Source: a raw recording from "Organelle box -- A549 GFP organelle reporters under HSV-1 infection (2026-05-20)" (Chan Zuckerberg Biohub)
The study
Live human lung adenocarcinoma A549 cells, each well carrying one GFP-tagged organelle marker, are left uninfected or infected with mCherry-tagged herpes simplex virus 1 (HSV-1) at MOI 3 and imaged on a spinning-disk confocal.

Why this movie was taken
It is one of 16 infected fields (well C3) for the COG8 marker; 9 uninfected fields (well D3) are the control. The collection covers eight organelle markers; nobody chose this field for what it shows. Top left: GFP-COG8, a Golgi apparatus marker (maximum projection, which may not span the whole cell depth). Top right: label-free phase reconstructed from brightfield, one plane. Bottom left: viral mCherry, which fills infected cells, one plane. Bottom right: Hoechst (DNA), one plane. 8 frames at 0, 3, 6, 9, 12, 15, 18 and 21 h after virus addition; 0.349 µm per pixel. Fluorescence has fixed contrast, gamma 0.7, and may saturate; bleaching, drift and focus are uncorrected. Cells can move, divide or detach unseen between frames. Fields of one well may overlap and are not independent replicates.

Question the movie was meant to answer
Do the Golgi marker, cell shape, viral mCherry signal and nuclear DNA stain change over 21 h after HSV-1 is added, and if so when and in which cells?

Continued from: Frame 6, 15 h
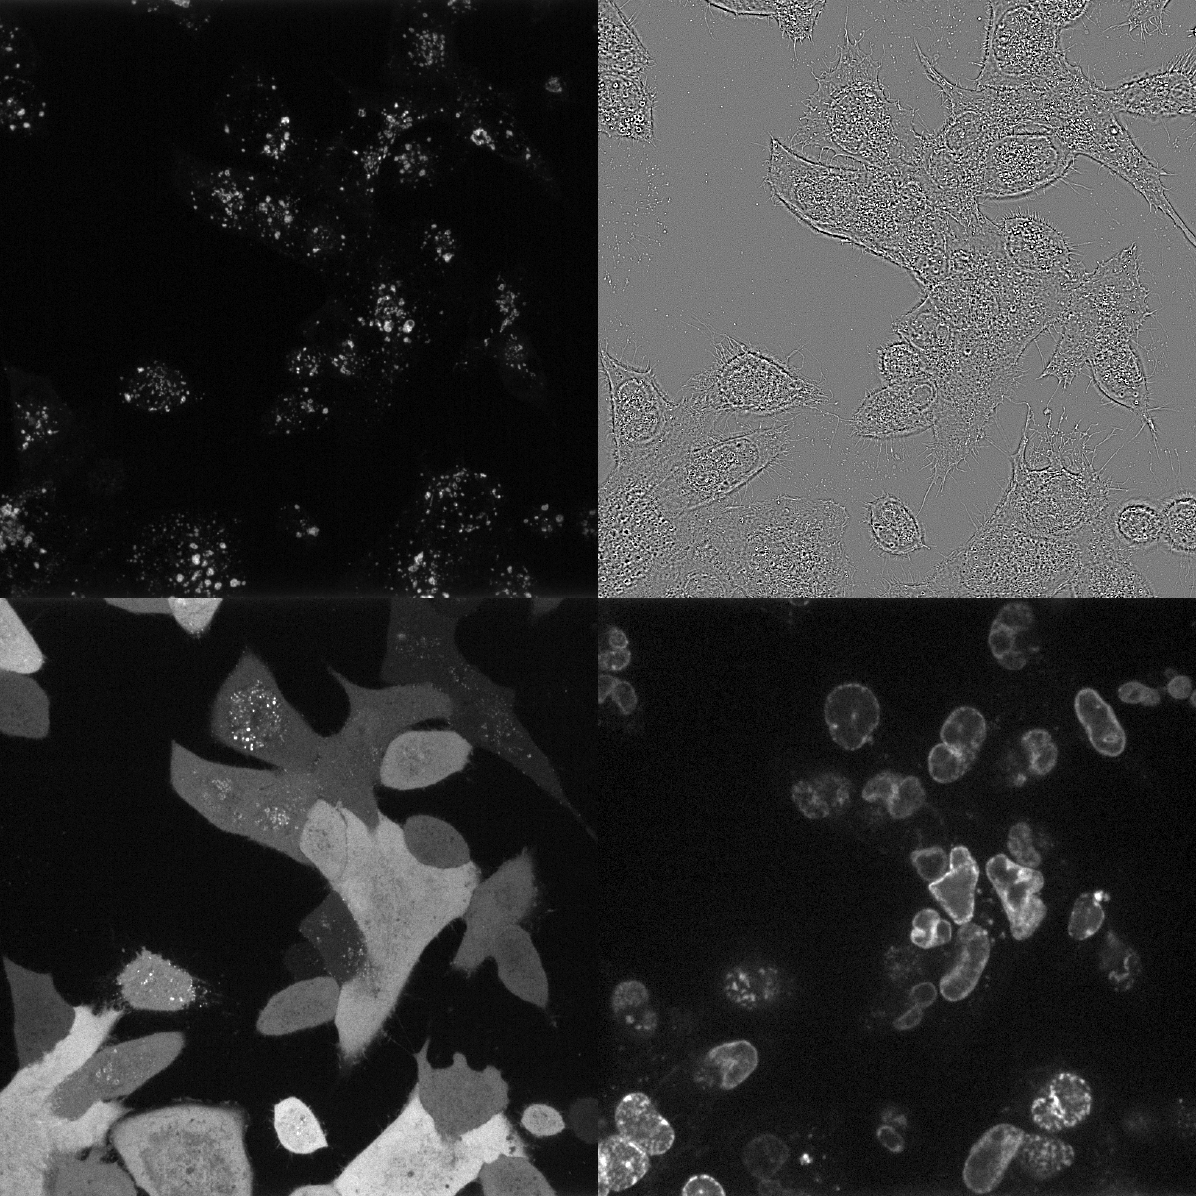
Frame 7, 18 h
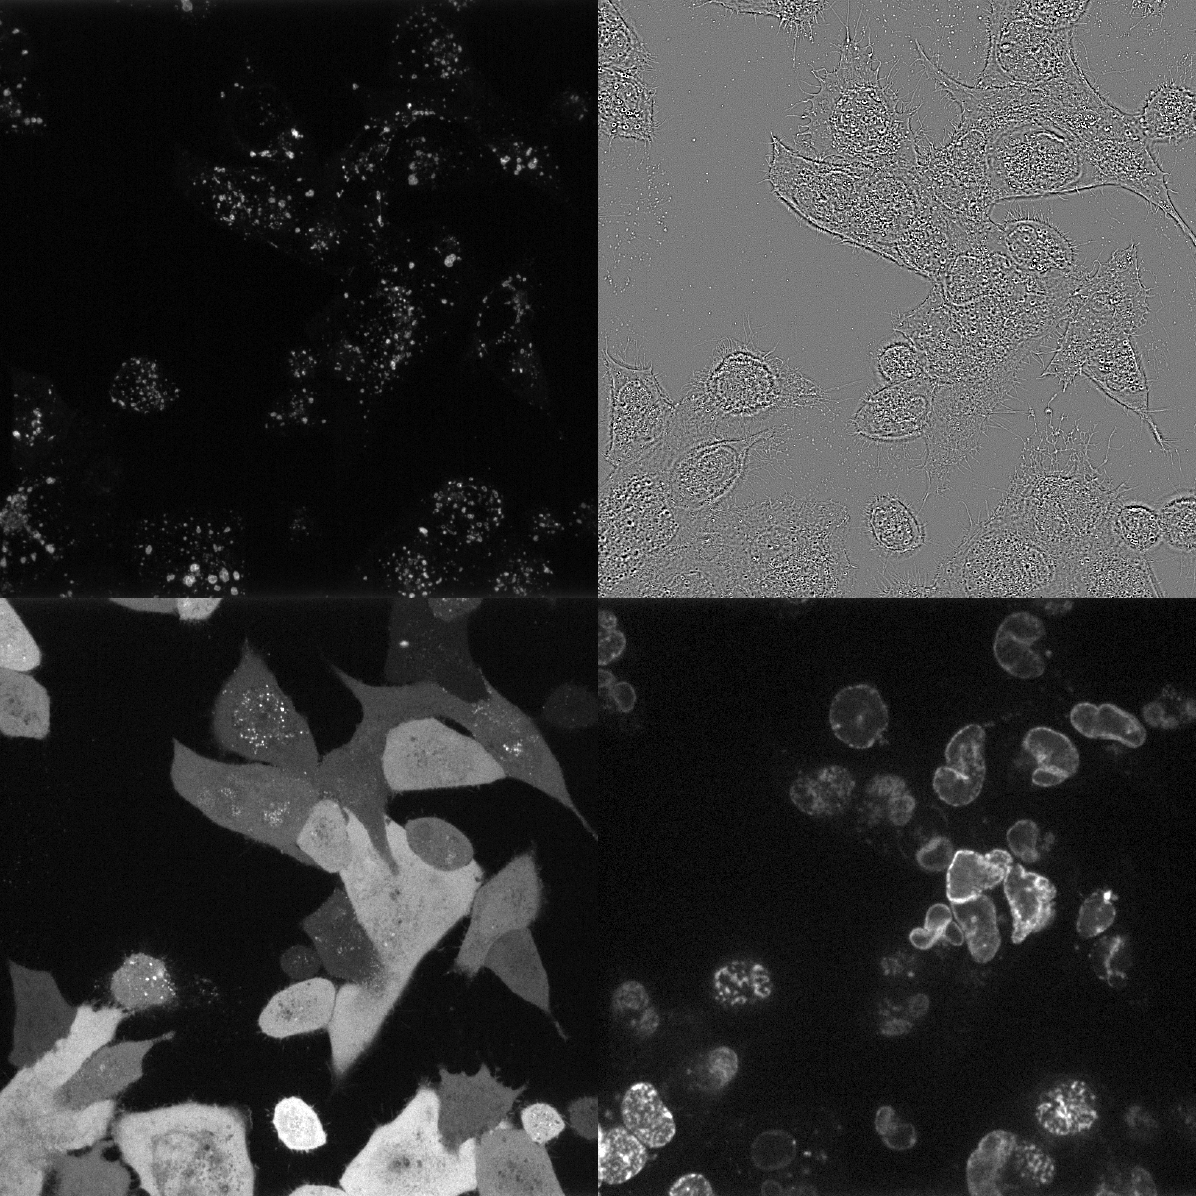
The infection is now finishing what it started in the Golgi, while viral expression climbs most in cells that lagged. The large central cell, which held big COG8 bodies at 15 h, now has mostly fine dots spread through its cytoplasm, so these bodies have probably broken up or dispersed. Some lower-margin cells still keep large round COG8 bodies, so the end state differs between cells.

mCherry rises clearly in the oval cell below the central one and in a left-edge cell. In the upper-right elongated cell, puncta have gathered beside the nucleus close to its COG8 cluster, consistent with viral assembly or reporter aggregation. The left-hand pair of the upper group still shares one even mCherry fill around two nuclei, as fused cells would.

The puncta-bearing cell at the gap, already shrinking at 15 h, has become nearly round, with puncta left along its retraction path and coarse chromatin clumps. The central nuclei show sharp DNA rims around paler interiors, as expanding replication compartments would produce. Rounding is still selective: a far-right cell with barely visible mCherry rounds, while the bright oval cell above the centre spreads and its nucleus looks larger.

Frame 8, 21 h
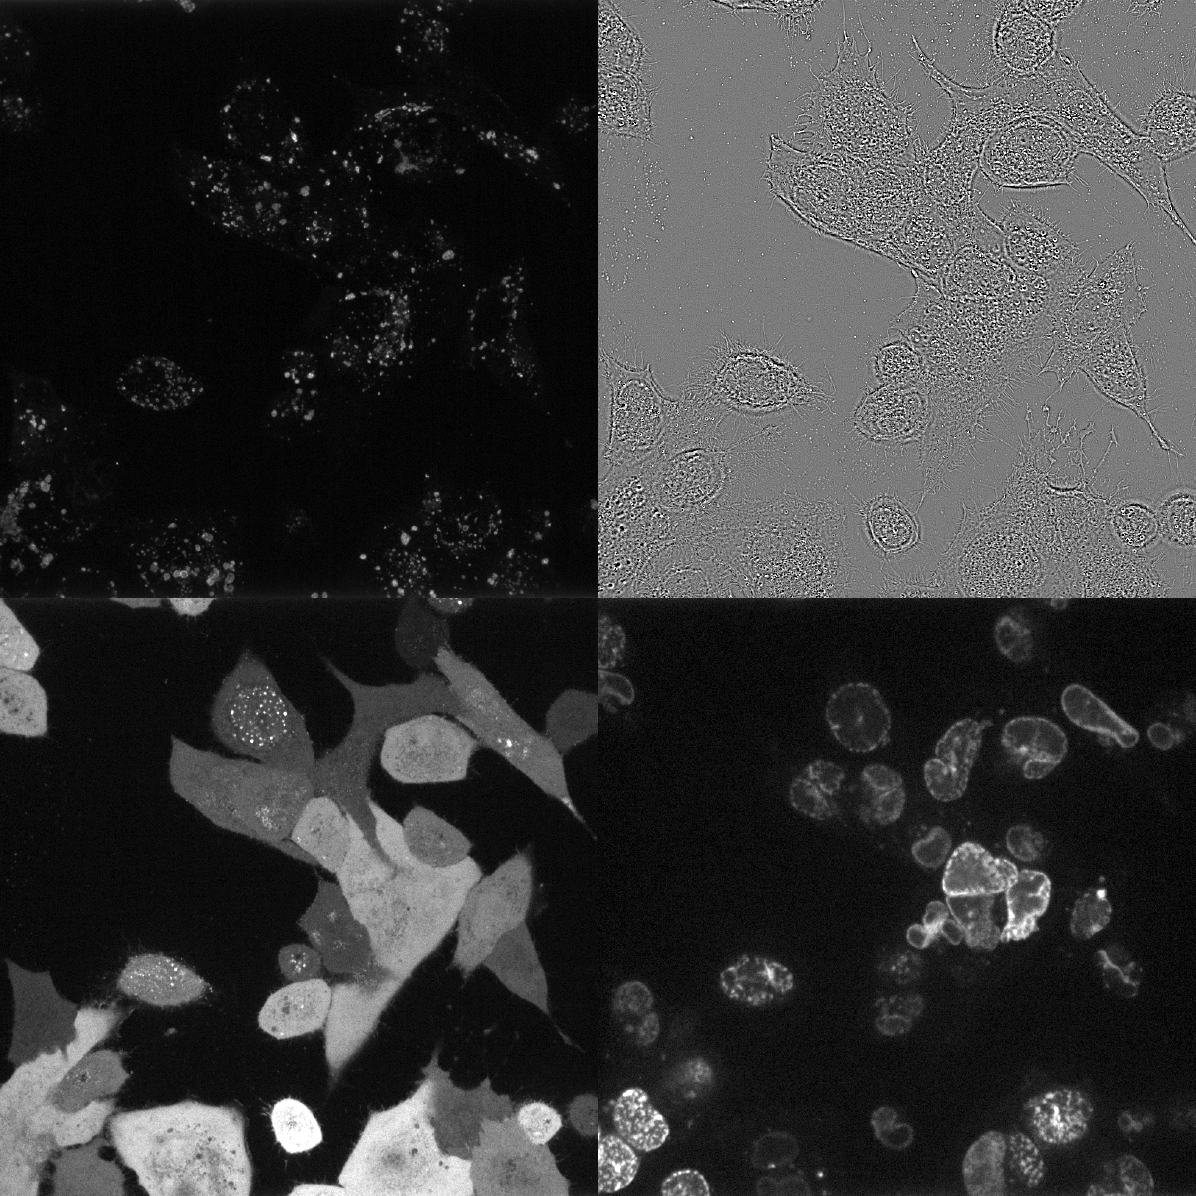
Viral expression is levelling off in the early cells, while slower cells still gain mCherry, including the upper-right elongated cell and the far-right rounded one. In the upper cell, mCherry puncta are now brighter and spread across the whole nuclear footprint, with host DNA mostly confined to a beaded rim. Nuclear capsid assembly sites could look like this, but so could reporter aggregates; some fluorescent tags on an HSV-1 capsid protein do aggregate in nuclei (PMC3432071). The small round cell beside the central one has also gained a cluster of bright puncta.

The Golgi has not re-formed. COG8 stays in scattered dots, while lower-margin cells keep large bodies, some with hollow centres, suggesting swollen vesicles with COG8 at their surface. In the upper cell, COG8 dots now ring the nucleus.

The puncta-bearing gap cell has lengthened again into a short spindle, and its speckled nucleus with it, so its rounding at 18 h was not a step straight to detachment. It covers only about half the area it did at 12 h, so the recovery is partial. The dim top cell has instead retracted and its nucleus looks smaller. Most infected cells remain attached at 21 h.

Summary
HSV-1 uses the host nucleus to copy its genome and normally uses trans-Golgi or endosomal membranes to envelope its capsids; in these A549 cells both compartments were rebuilt as viral expression rose. At 0 h there was no mCherry and COG8 mostly marked one compact juxtanuclear Golgi per cell. A trace of mCherry appeared in two adjacent cells at 3 h, in a clear minority at 6 h, in most cells by 9 to 12 h and nearly all by 15 h, with late starters still gaining at 21 h. COG8 began to scatter in some cells at 6 to 9 h, was commonly fragmented by 12 h, and took its largest step to dispersal between 12 and 15 h, when the brightest cell's Golgi also began to break up. Golgi did not re-form. Host DNA became rim-confined, hollow or speckled, probably because viral replication compartments displaced it. Cells pulled apart most between 3 and 9 h, with and without visible mCherry; later some respread partly. Two upper cells lost the border between them at 15 h, possibly by fusion. Most cells remained attached at 21 h.

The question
Yes: viral mCherry, Golgi, cell shape and DNA pattern all change. mCherry is first traceable in two cells at 3 h, is present in a minority at 6 h and in nearly all by 15 h. COG8 goes from compact clusters (0 to 3 h) to scattered dots (15 to 21 h), with larger bodies in some cells: large connected pieces fall from about 98% of COG8 area at 0 h to 57% at 12 h and 19% at 21 h. DNA pattern changes start in the brightest cell at 6 h and are widespread by 12 to 21 h. Cell-free area grows from 16% at 3 h to 34% at 9 h, then falls to 23%. Three uninfected fields show no mCherry, keep mostly compact COG8 and textured nuclei, close their gaps by 9 h and go on dividing, so dispersal, hollowed DNA and retraction go with infection; two other infected fields of this well disperse COG8 and retract similarly. Only one well of each was compared. Retraction is the change that most often precedes visible mCherry. Overall Hoechst fading also occurs without virus and is not evidence of infection. Three-hour gaps blur order and cell identity.

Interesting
1. Reporter level does not predict Golgi breakup. The early brightest cell kept clustered COG8 until 12 h, while dimmer cells scattered earlier. Cell-specific microtubule or trafficking state may set the timing; in other HSV-1-infected cells fragmentation comes late and accompanies loss of the microtubule-organising centre (PMC7948757). I am fairly confident of the mismatch, not of its cause. Track single cells every 20 minutes with a tubulin marker, and test microtubule stabilisation.

2. COG8 ends in two forms: fine dots, or large round, sometimes hollow bodies in lower-margin cells. The latter could be swollen Golgi vesicles, or COG8 redirected to endosomes or degradative compartments. Confidence is moderate for the forms, low for identity. Co-stain for GM130, TGN46 and LAMP1, with correlative electron microscopy.

3. One upper cell accumulates mCherry puncta over its nucleus from 12 h, while neighbours of similar or greater brightness stay diffuse. This could be capsid assembly, or reporter aggregation in or above the nucleus; confidence in either is low. Take z-stacks, stain for capsid protein and ICP8, and block viral DNA replication.

4. Two upper cells with a twofold mCherry difference and a sharp border at 12 h share one even level from 15 h onward. Local fusion is my guess, with moderate to low confidence, because a dim cell can also catch up by itself. Image a membrane marker every few minutes.

